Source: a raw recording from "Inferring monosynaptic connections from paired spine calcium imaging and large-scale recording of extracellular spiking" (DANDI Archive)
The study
The authors grow embryonic rat cortical neurons on high-density microelectrode arrays (26,400 electrodes), image calcium in dendrites and spines while about 1,000 electrodes record spiking, and ask whether the neuron driving a given spine can be identified by matching its calcium signal to the recorded spike trains.

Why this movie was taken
It is one of many such paired recordings, not chosen for what it shows, and may be uneventful. It films Wistar rat culture 3445; no stimulus or drug is recorded. A fluorescent calcium indicator, not named in the file, makes cell bodies, dendrites and spines brighter when calcium rises. One grey panel shows the whole field in a single spinning-disk confocal plane; any faint regular background grid is the chip's electrodes. Electrodes recorded 179 sorted units at the same time, not necessarily the cells in view. Imaging ran at 9.8 frames/s; this excerpt (raw frames 1179-1718 of 1800) averages 3 raw frames per frame, about 0.3 s each, for 0-54.92 s, so faster changes are blurred. Pixels are binned 2x2, contrast is fixed (gamma 0.6), and motion and bleaching are uncorrected. Scale is not recorded; the picture may be rotated or mirrored.

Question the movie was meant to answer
Does calcium fluorescence change in the cell bodies, dendrites and spines in view during spontaneous activity, and if so where and when?

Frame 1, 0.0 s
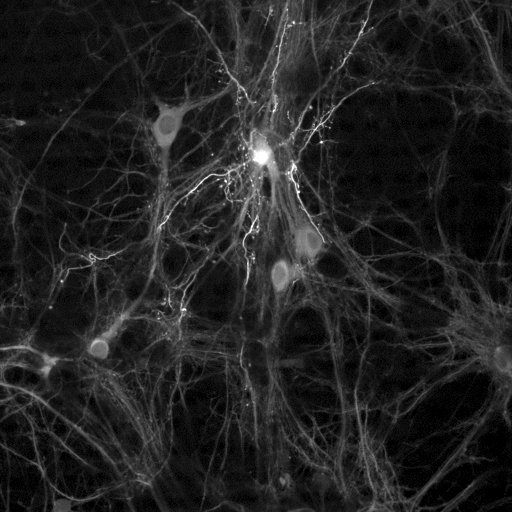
These rat cortical neurons have rewired themselves in culture into a spontaneously active network: axons release glutamate or GABA onto dendrites, and excitatory contacts mostly end on spines. Glutamate opens AMPA receptors and, when the membrane is depolarised enough to relieve magnesium block, NMDA receptors, which admit calcium into the spine. Spikes travelling back into the dendrites open voltage-gated channels and raise calcium more widely. The indicator reports both, so the spread of a signal helps separate synaptic input from the cell's own firing, while the electrodes beneath record candidate presynaptic spikes.

At this moment several somata show moderate cytoplasmic signal around a darker nucleus, the usual picture when indicator stays out of the nucleus in intact cells. Their processes run through a dense mesh of dim neurites. One central soma is far brighter, and around it lie bright, knobbly stretches of neurite whose side protrusions look like dendritic spines, though some beads could be axonal varicosities. These stretches may be parts of one strongly labelled neuron, broken up where its dendrites leave the confocal plane, or they may hold locally raised calcium. A single frame cannot separate high indicator content from high calcium; only brightening and decay over time will.

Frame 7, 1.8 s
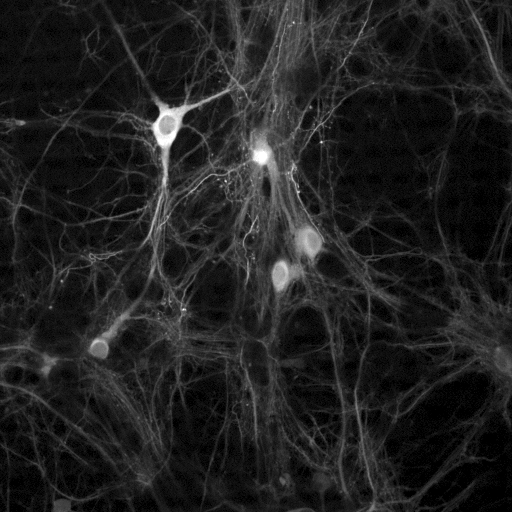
The network fired a synchronous burst, and then one neuron fired again by itself. Within 0.3 s, somata and the neurite mesh across the field brightened almost together. The two neighbouring somata below the centre, and the large multipolar neuron to their left, each rose to about three times their starting signal by 0.6 s; the mesh then faded over roughly a second, and the paired somata more slowly. Recurrent glutamatergic excitation probably recruited these cells, with spikes opening voltage-gated calcium channels; the slower fade reflects calcium extrusion and buffering plus indicator unbinding. The 0.3 s averaging hides who led.

By 1.8 s the multipolar neuron, already dimming after the burst, has brightened again through its soma and several dendrites while the others keep falling. That cell-wide pattern fits its own spikes invading the dendrites rather than input at single spines.

The knobbly neurites, bright before the burst, gained little from it and stayed high until about 1.2 s, when the mesh was nearly clear; they have now lost almost half that signal. Much of their brightness was therefore raised calcium, probably kept up by continued spiking or dendritic depolarisation. The central soma stays bright, which leaves high indicator content or persistently high calcium possible.

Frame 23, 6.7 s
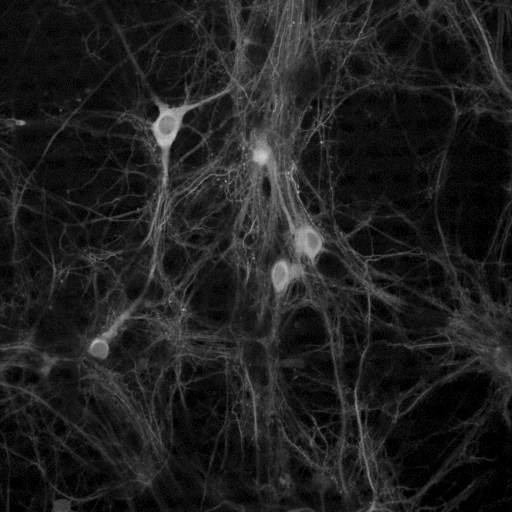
The network fired a second shared burst, a little over four seconds after the first, and single neurons discharged on their own before it. The large multipolar neuron dimmed after its 1.8 s event, then brightened again through soma and dendrites at 3.1-3.4 s. The upper of the paired neurons flickered briefly at 3.1 s, but the mesh stayed quiet. Either intrinsic excitability or input that most neighbours lack could drive these solo events.

At 4.6 s the paired somata, knobbly neurites and mesh brightened together, and by 4.9 s the lower-left neuron and its long ascending dendrite had joined. The multipolar neuron doubled its signal, so its recent solo firing did not keep it from taking full part. By 5.5 s thin neurites had lost most of their extra calcium, and somata were near their pre-burst level by 6.4 s. At 6.7 s several cells are beginning to rise again. A whole-cell rise like this masks any input at single spines.

The central soma faded, rebounded with the burst and is now far dimmer than at 1.8 s, so much of its earlier brightness was probably raised calcium rather than high indicator content alone.

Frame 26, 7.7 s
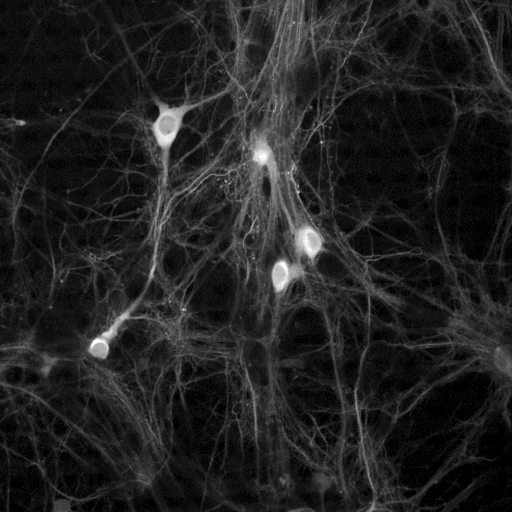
The network fired a third shared burst, only about 2.3 seconds after the second, so recurrent excitation recovered sooner than the earlier four-second gap suggested. After a faint rise at 6.7 s, the two neighbouring somata, the lower-left neuron with its ascending dendrite, the knobbly neurites and the surrounding mesh had all brightened by 7.1 s. The central soma rose too.

The decay separates the compartments: by 7.7 s most thin neurites are nearly back to their earlier level, while the paired somata and the lower-left soma with its thick proximal dendrite remain bright. Thin processes have more membrane per volume, so pumps and exchangers probably clear their calcium faster; somata may also have admitted more.

The multipolar neuron joined fully, nearly doubling its signal through soma and proximal dendrites, and its soma stays high at 7.7 s. All the cells followed here peaked within 0.3 s of one another, so this burst left little room for delayed recruitment. Whether any one cell helps trigger bursts remains open.

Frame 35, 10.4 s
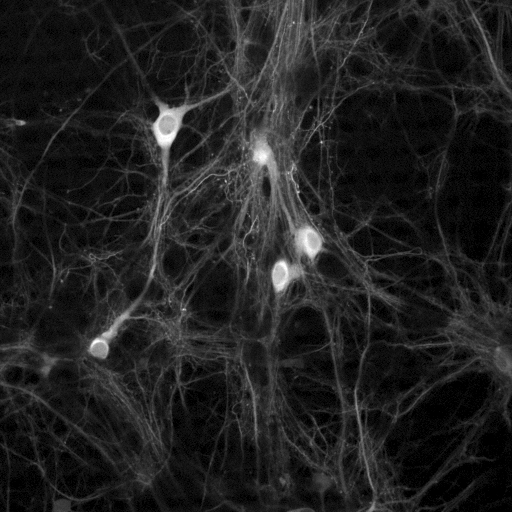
The network fired a fourth shared burst, about 2.8 seconds after the third, and this time its build-up can be seen. While other cells were still clearing calcium, the lower-left neuron fired alone at 8.6-8.9 s, lighting its soma and ascending dendrite. By 9.2 s most somata were near their dimmest, yet a few thin neurites, including one descending past the central soma, had brightened. At 9.5 s the lower of the paired somata had a bright cytoplasmic rim, close to its peak, while its partner was still rising. By 9.8 s somata, dendrites, spine-like protrusions and the mesh were all bright. Recurrent excitation probably grew from a small active subset until it recruited most cells. The descending neurite had also lit at 8.0-8.3 s without a burst, so it need not be part of that subset; it could be an axon or dendrite of a neuron outside the plane.

The multipolar neuron was dim before this burst, with no clear solo discharge, so bursts do not seem to need one. It then rose strongly, and at 10.4 s remains brighter than at the same stage of burst three, while the lower-left soma is dimmer: participation varies cell by cell. Thin neurites have again cleared fastest.

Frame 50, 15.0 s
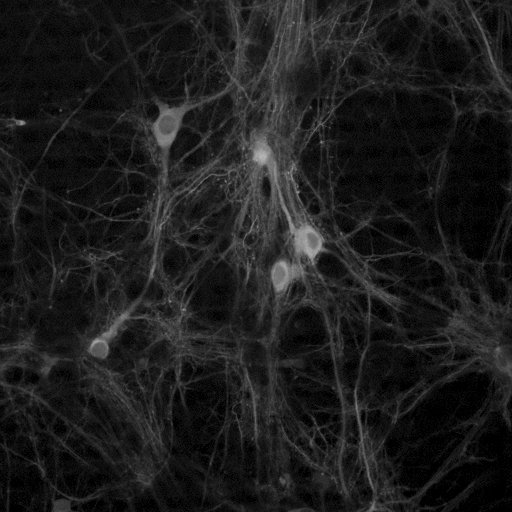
The network moved from shared bursts to smaller, mixed groups of active cells. At 11.7-12.0 s a neuron at the lower-left edge brightened through its soma and processes, while the lower of the paired somata regained signal as its partner kept fading. At 12.9 s that lower neuron led a partial event, brightening alone through its soma and a process; its partner followed at 13.2 s, and by 13.5 s both somata and the thick process between the upper soma and the central one were bright. The knobbly neurites rose only slightly, and the multipolar and lower-left neurons hardly at all. Recurrent excitation probably reached only a subset: residual synaptic depression, inhibition or afterhyperpolarisation could each have spared the rest, and calcium cannot tell these apart.

The thin neurite descending past the central soma lit at 10.7, 12.6-12.9 and 14.1 s, roughly every one and a half to two seconds. Such regular firing continues whether or not cells are recruited around it, so its activity is not enough to ignite the network.

At 15.0 s the upper paired neuron's thick process is bright again while its neighbour's soma dims, fitting renewed firing or local dendritic calcium entry.

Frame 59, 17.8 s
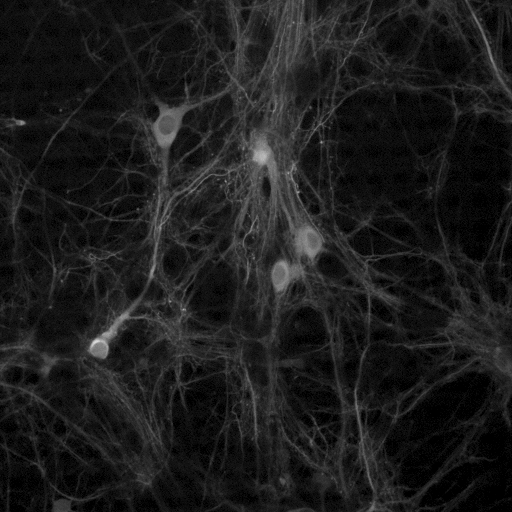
The network fired a fifth shared burst, about 5.5 seconds after the fourth, and the lower-left neuron joined late. At 15.3 s the paired somata, knobbly neurites and mesh had all peaked, but that neuron's soma and proximal dendrite had made less than half of their rise. They peaked at 15.6 s, when most other processes were already fading. Inhibition during the burst could have delayed its spikes; slow recruitment is also possible. The upper paired neuron's process, bright at 15.0 s, now looks like early recruitment into this burst. The multipolar neuron, which had more than doubled its signal in the previous burst, rose by less than half and contributed little.

The lower-left neuron then dimmed and fired again nearly alone at 17.2 s, so solo discharge is not special to the multipolar neuron. Its soma, ascending dendrite and finer branches running toward the central soma lit together, suggesting that those branches are its own and that spikes invaded them. The edge neuron also rose slightly at 16.9-17.2 s. Some of these branches were already bright at 15.3 s, perhaps from synaptic input before somatic firing, though overlapping neurites could explain it. By 17.8 s the branches had dimmed more than the soma.

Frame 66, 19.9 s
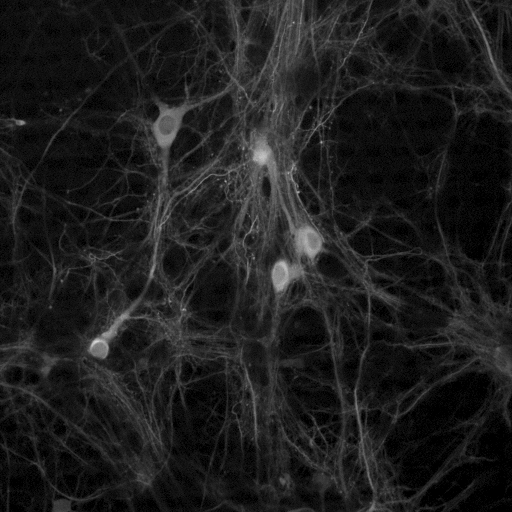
The network fired a sixth shared burst, nearly four seconds after the fifth, and the lower-left neuron again peaked slightly late. Calcium fell smoothly through 18.4 s; at 18.7 s the upper paired neuron and the knobbly neurites had risen slightly, and by 19.0 s the paired somata, knobbly neurites and mesh were all at their peak, so the build-up took about 0.6 s.

The lower-left soma had by then made about 60 per cent of its rise and its ascending dendrite about 80 per cent; both peaked at 19.3 s while nearly everything else was fading. The delay is therefore smaller than in the fifth burst, and this cell kept pace in the third, so the lag is not fixed. Strong early inhibition, released as the burst wanes, would fit; so would weaker excitatory drive, or afterhyperpolarisation left by its solo discharge.

The multipolar neuron rose only modestly. By 19.9 s thin neurites were nearly back to their earlier level, while the paired somata still held extra calcium.

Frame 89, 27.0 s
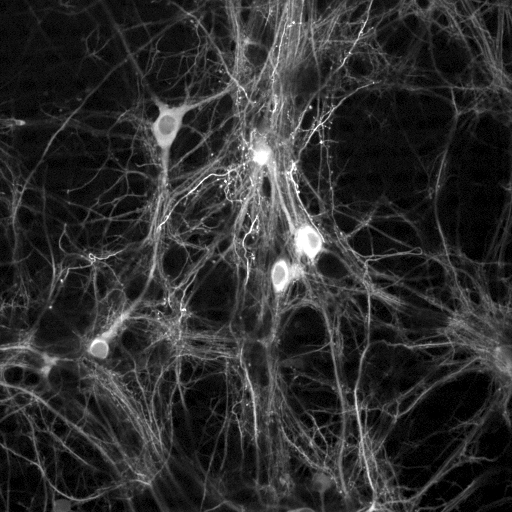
The network is firing shared bursts more closely together. Calcium peaked in the paired somata, knobbly neurites and mesh at 20.9, 22.7, 24.5 and 27.0 s, so recurrent excitation reignited after as little as 1.8 seconds. In excitatory cortical cultures bursts come in series about a second apart, a pattern attributed to facilitation outlasting depression (PMC3795681); something similar may help here. The burst at 20.9 s began in the upper paired neuron, which was bright at 20.6 s while the knobbly neurites were still low. The multipolar neuron hardly took part until 27.0 s.

The lower-left neuron kept pace at 20.9 s and lagged at 22.7 and 24.5 s, peaking about 0.3 s after the mesh. Before the last burst it led: its soma and ascending dendrite climbed steadily from 25.8 s and peaked at 26.7 s. The edge neuron and knobbly neurites also rose at 25.8-26.1 s, while the paired somata stayed low. A fixed circuit delay therefore cannot explain its timing; state-dependent inhibition or varying drive could.

The central soma has rebounded strongly, supporting the view that its signal follows calcium. Spine-like protrusions brighten with their shafts, so single inputs stay hidden.

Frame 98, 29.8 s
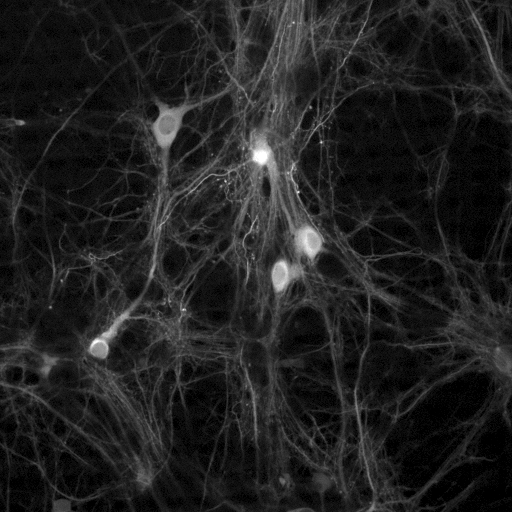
One neuron kept its calcium high between bursts while its neighbours cleared theirs. From 27.3 to 28.2 s the paired somata and surrounding mesh fell, yet the knobbly neurites and central soma stayed near their burst level, and so did the neuron at the lower-left edge. Thin processes usually clear fastest here, so this plateau probably needs continued calcium entry from ongoing spikes or a sustained dendritic depolarisation. Because knobbly neurites on several sides of the central soma hold calcium together, they more likely belong to one spiny neuron, probably that soma's, than to many cells with local inputs. The edge neuron's matching plateau suggests shared drive or a connection. The thin descending neurite, which had been lighting every couple of seconds, was silent from about 26 s until 29.8 s, its longest pause so far.

By 28.8 s another shared burst had raised calcium in the paired somata, multipolar neuron and mesh, within two seconds of the last. The knobbly neurites did not rise above their plateau and had dimmed clearly by 29.8 s, so inhibition or afterhyperpolarisation recruited by the burst may have ended it.

The lower-left neuron lagged once more: it had made about 40 per cent of its rise at 28.8 s and peaked at 29.1 s as the mesh faded.

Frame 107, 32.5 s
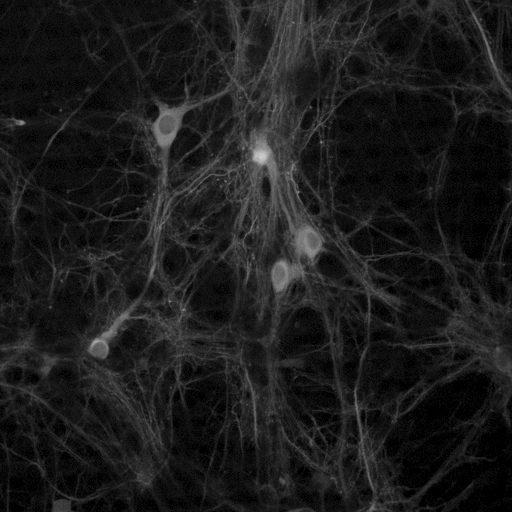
The network is resting between shared bursts, although individual cells still fire. Calcium falls in the paired somata, lower-left neuron and mesh through 30.7 s. At 31.3 s the upper paired neuron brightens again through its soma and thick process while its partner barely changes, and by 31.6 s it is fading. That pattern fits a brief discharge of its own, so the pair's usual synchrony probably comes from shared burst input rather than obligatory coupling. Some knobbly neurites brighten slightly too, so a few other cells may have joined.

The thin neurite descending past the central soma lights at 30.1 s and again at 31.6-31.9 s, yet no burst has followed by 32.5 s. This again shows that its activity alone does not ignite the network; low excitability after the closely spaced bursts could contribute.

The central soma and knobbly neurites have both lost much of their earlier signal, consistent with the plateau having ended and with one shared neuron, though not proving it.

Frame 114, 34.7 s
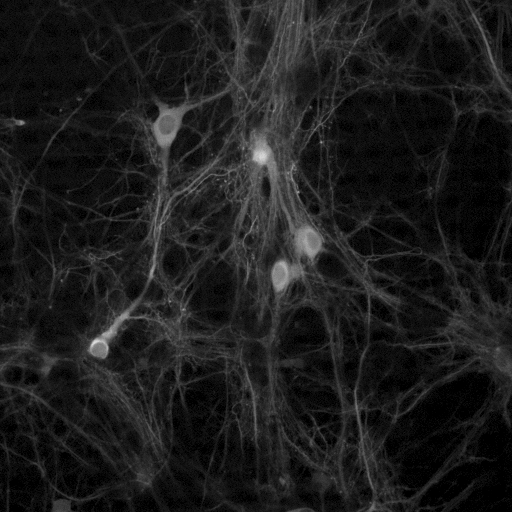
The network fired another shared burst, about four seconds after the last full one. By 32.8 s the paired somata, multipolar neuron, knobbly neurites and mesh had all brightened, and most somata were brighter still at 33.1 s, so excitation probably outlasted a single averaged frame. The quieter interval may have let synapses refill their vesicles.

The lower-left neuron had made about a third of its rise at 32.8 s, when the knobbly neurites had made two thirds, and it peaked at 33.1 s. The multipolar neuron was almost equally slow, so the delay is not peculiar to one cell this time. At 34.7 s the lower-left soma and dendrite rise slightly again, probably a small discharge after thin neurites have cleared.

In the paired somata, the cytoplasmic rim brightened first; the nuclear region caught up by 33.1 s and then faded slowly. In hippocampal neurons calcium crosses the nuclear envelope without measurable delay (PMC1950097), so the lag need not mean a barrier; diffusion and buffering inside the nucleus, or out-of-focus cytoplasm, could produce it.

The descending neurite lit again at 33.8-34.4 s. By now it has lit at least seventeen times between bursts, so a lead of about a second over any burst is not surprising and does not show that it recruits the network.

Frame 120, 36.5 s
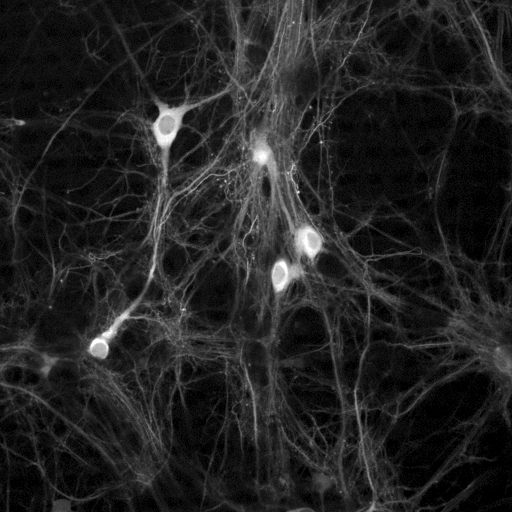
The network fired another shared burst, about three seconds after the last, and recruited it abruptly. Calcium fell slowly through 35.6 s, apart from a small discharge of the multipolar neuron at 35.3 s that lit its soma and proximal dendrite slightly; then somata, knobbly neurites and mesh all brightened by 35.9 s. The descending neurite gave no distinct signal in the second before, so bursts do not require its advance activity, although a lead shorter than the 0.3 s averaging would be hidden.

The multipolar neuron joined strongly, and its soma and proximal dendrites remain bright at 36.5 s while thin neurites have largely cleared. Because it had just fired on its own, lingering afterhyperpolarisation is unlikely to set how strongly it joins; stronger synaptic drive is more plausible.

The lower-left neuron had already made about three quarters of its rise by 35.9 s, like the multipolar neuron, and its soma and ascending dendrite peaked at 36.2 s as the mesh faded. That could be a shorter delay, or continued firing after most other cells had stopped.

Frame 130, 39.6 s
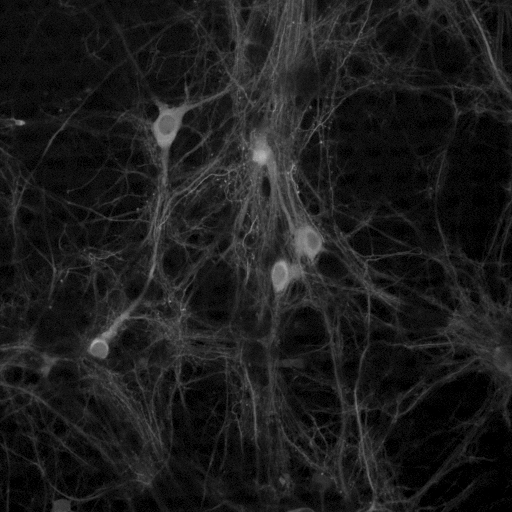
The network has left its shared burst behind, and single neurons and small groups now fire in turn. The multipolar neuron dimmed by 37.1 s, then brightened through its soma and proximal dendrites at 37.4 s while the paired somata kept fading. It fired this solo discharge about 1.5 s after joining the burst strongly, so any afterhyperpolarisation was too weak or brief to silence it, which weakens that explanation for its modest responses to other bursts.

At 38.0 s the lower-left neuron brightened through its soma, ascending dendrite and the branches toward the central soma, together with the neuron at the lower-left edge and its processes. A synaptic link or common input could pair them, but one coincidence proves neither. Because no shared burst was under way, the lower-left neuron's firing does not always need release from burst inhibition.

By 39.6 s both had dimmed and the whole field was quiet, so this local activity did not spread into a network burst.

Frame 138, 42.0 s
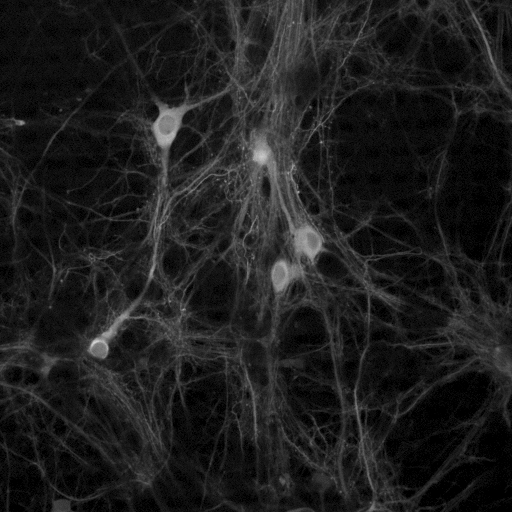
The network fired another shared burst, about four seconds after the last, straight out of quiet. Within one frame, by 39.9 s, the paired somata, knobbly neurites, spine-like protrusions and the whole mesh rose strongly. No early recruit was visible, so excitation probably ignited and spread faster than the 0.3 s averaging can resolve. The quiet second before it may have let synapses recover, favouring this strong recruitment.

Thin neurites had lost most of their signal by 40.5 s, but the multipolar neuron stayed bright into 40.8 s while the paired somata faded. It probably kept firing longer, though slower calcium clearance is possible. The lower-left neuron had made nearly four fifths of its rise at 39.9 s and peaked at 40.2 s, matching the multipolar neuron, so it shows no delay of its own here.

At 41.1-41.4 s the thin descending neurite lit again with no burst by 42.0 s. The upper paired soma and its thick process then brightened slightly at 42.0 s, perhaps a small discharge, while its partner hardly changed.

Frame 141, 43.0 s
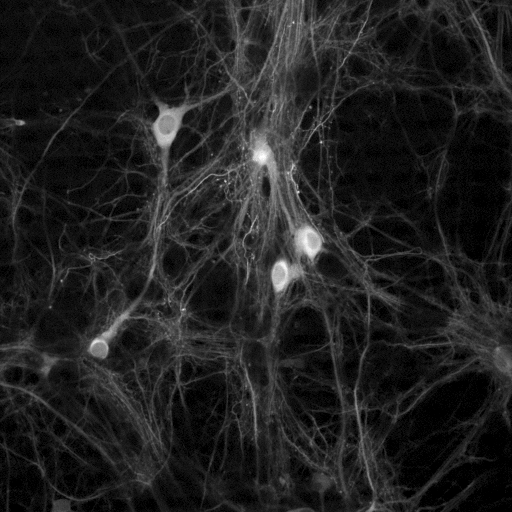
The network fired another shared burst about 2.4 seconds after the last, so it did not need a long rest to recruit widely. By 42.3 s the somata, knobbly neurites, spine-like protrusions and mesh were all bright, and the mesh had lost most of that signal by 43.0 s. The upper paired neuron's slight rise at 42.0 s now looks more like early recruitment than a separate discharge. The descending neurite lit about a second before this burst, but it does so every couple of seconds anyway, so that lead carries little weight.

The lower-left soma and proximal dendrite brightened with the others and gained nothing afterwards, so its usual lag is absent here; any circuit delay must be conditional.

In the paired somata, the cytoplasm brightened strongly first; the nuclear region rose further by 42.6 s and stayed bright as the rim faded, again fitting later calcium entry into the nucleus. The multipolar neuron faded sooner than after the previous burst, suggesting briefer firing.

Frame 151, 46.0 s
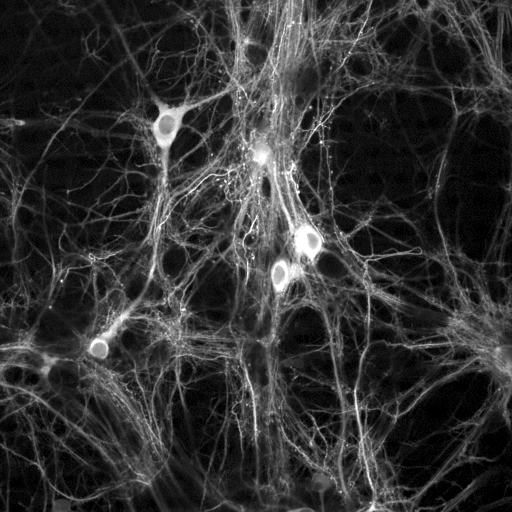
The network fired another shared burst about 3.7 seconds after the last, and the lower-left neuron was active well before it. While most cells drained their calcium through 45.1 s, that neuron fired nearly alone at 44.2 s and again at 45.4-45.7 s, each time through its soma and ascending dendrite, while the knobbly neurites stayed dim. By 46.0 s nearly the whole mesh was bright. The second discharge may mark early recruitment, but the one at 44.2 s ignited nothing for nearly two seconds, so the order does not show that it triggered the burst.

The paired somata now have bright cytoplasm around darker nuclei, as expected early in a rise. During the preceding decay the lower one regained some signal at 43.6 s and kept it longer than its partner, probably from extra spikes.

The knobbly neurites, their spine-like protrusions and the central soma rose together, which keeps open the possibility that they form one neuron. The central soma is close to the brightest level that can be displayed, so the sizes of their rises cannot be compared.

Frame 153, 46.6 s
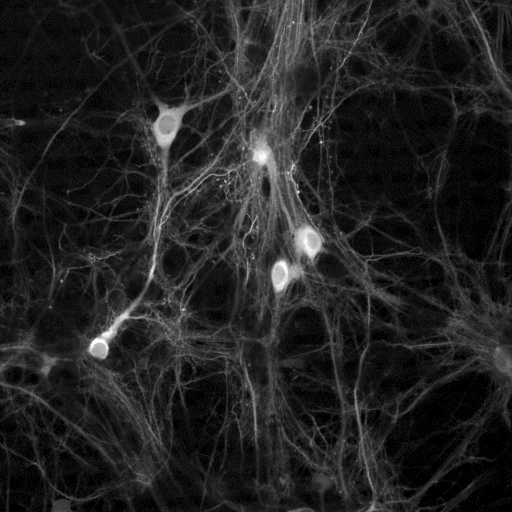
The network burst is ending, but the lower-left neuron keeps its calcium high. Already raised before the burst, it stepped up with the others at 46.0 s, gained a little more at 46.3 s while most of the mesh was dimming, and remains bright at 46.6 s through its soma, ascending dendrite and branches toward the central soma. Having been active before the burst did not cut short its activity afterwards, so it probably goes on spiking as the network falls silent. Release from inhibition at the burst's peak would fit, but calcium cannot show it.

Elsewhere, calcium is clearing at compartment-specific rates. The knobbly neurites dimmed sharply while the central soma held most of its signal, as expected if thin processes extrude calcium faster; their ownership remains unresolved. In the paired somata, the nuclear regions brightened by 46.3 s, then the cytoplasmic rims faded more than the nuclei, again consistent with later calcium entry into the nucleus.

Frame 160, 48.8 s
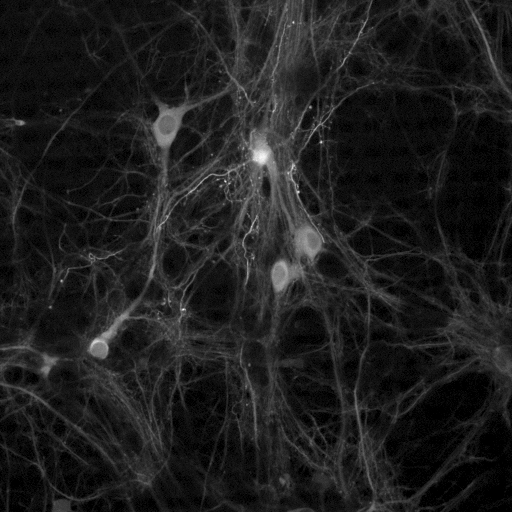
The network's burst decayed, and one spiny neuron then discharged largely apart from it. Calcium fell in the paired somata and mesh through 47.2 s. By 47.9 s the knobbly neurites on every side of the central soma had brightened together, with their spine-like protrusions, and they were brighter still at 48.2 s, while the paired somata, multipolar and lower-left neurons showed only slight rises or none.

The central soma rose too, staying very bright at 48.5 s as the neurites began to fade. This joint event, with the mesh almost quiet, strengthens the suggestion that these neurites are its dendrites; a larger cell body should also clear more slowly. Repeated spikes invading the dendrites probably drove it, though a dendritic plateau could contribute. Because spines lit with shafts across the arbor, they do not mark single inputs.

The neuron at the lower-left edge brightened and faded in step with the knobbly neurites, peaking at 48.2 s, so shared input or a connection is possible. No network burst has followed by 48.8 s.

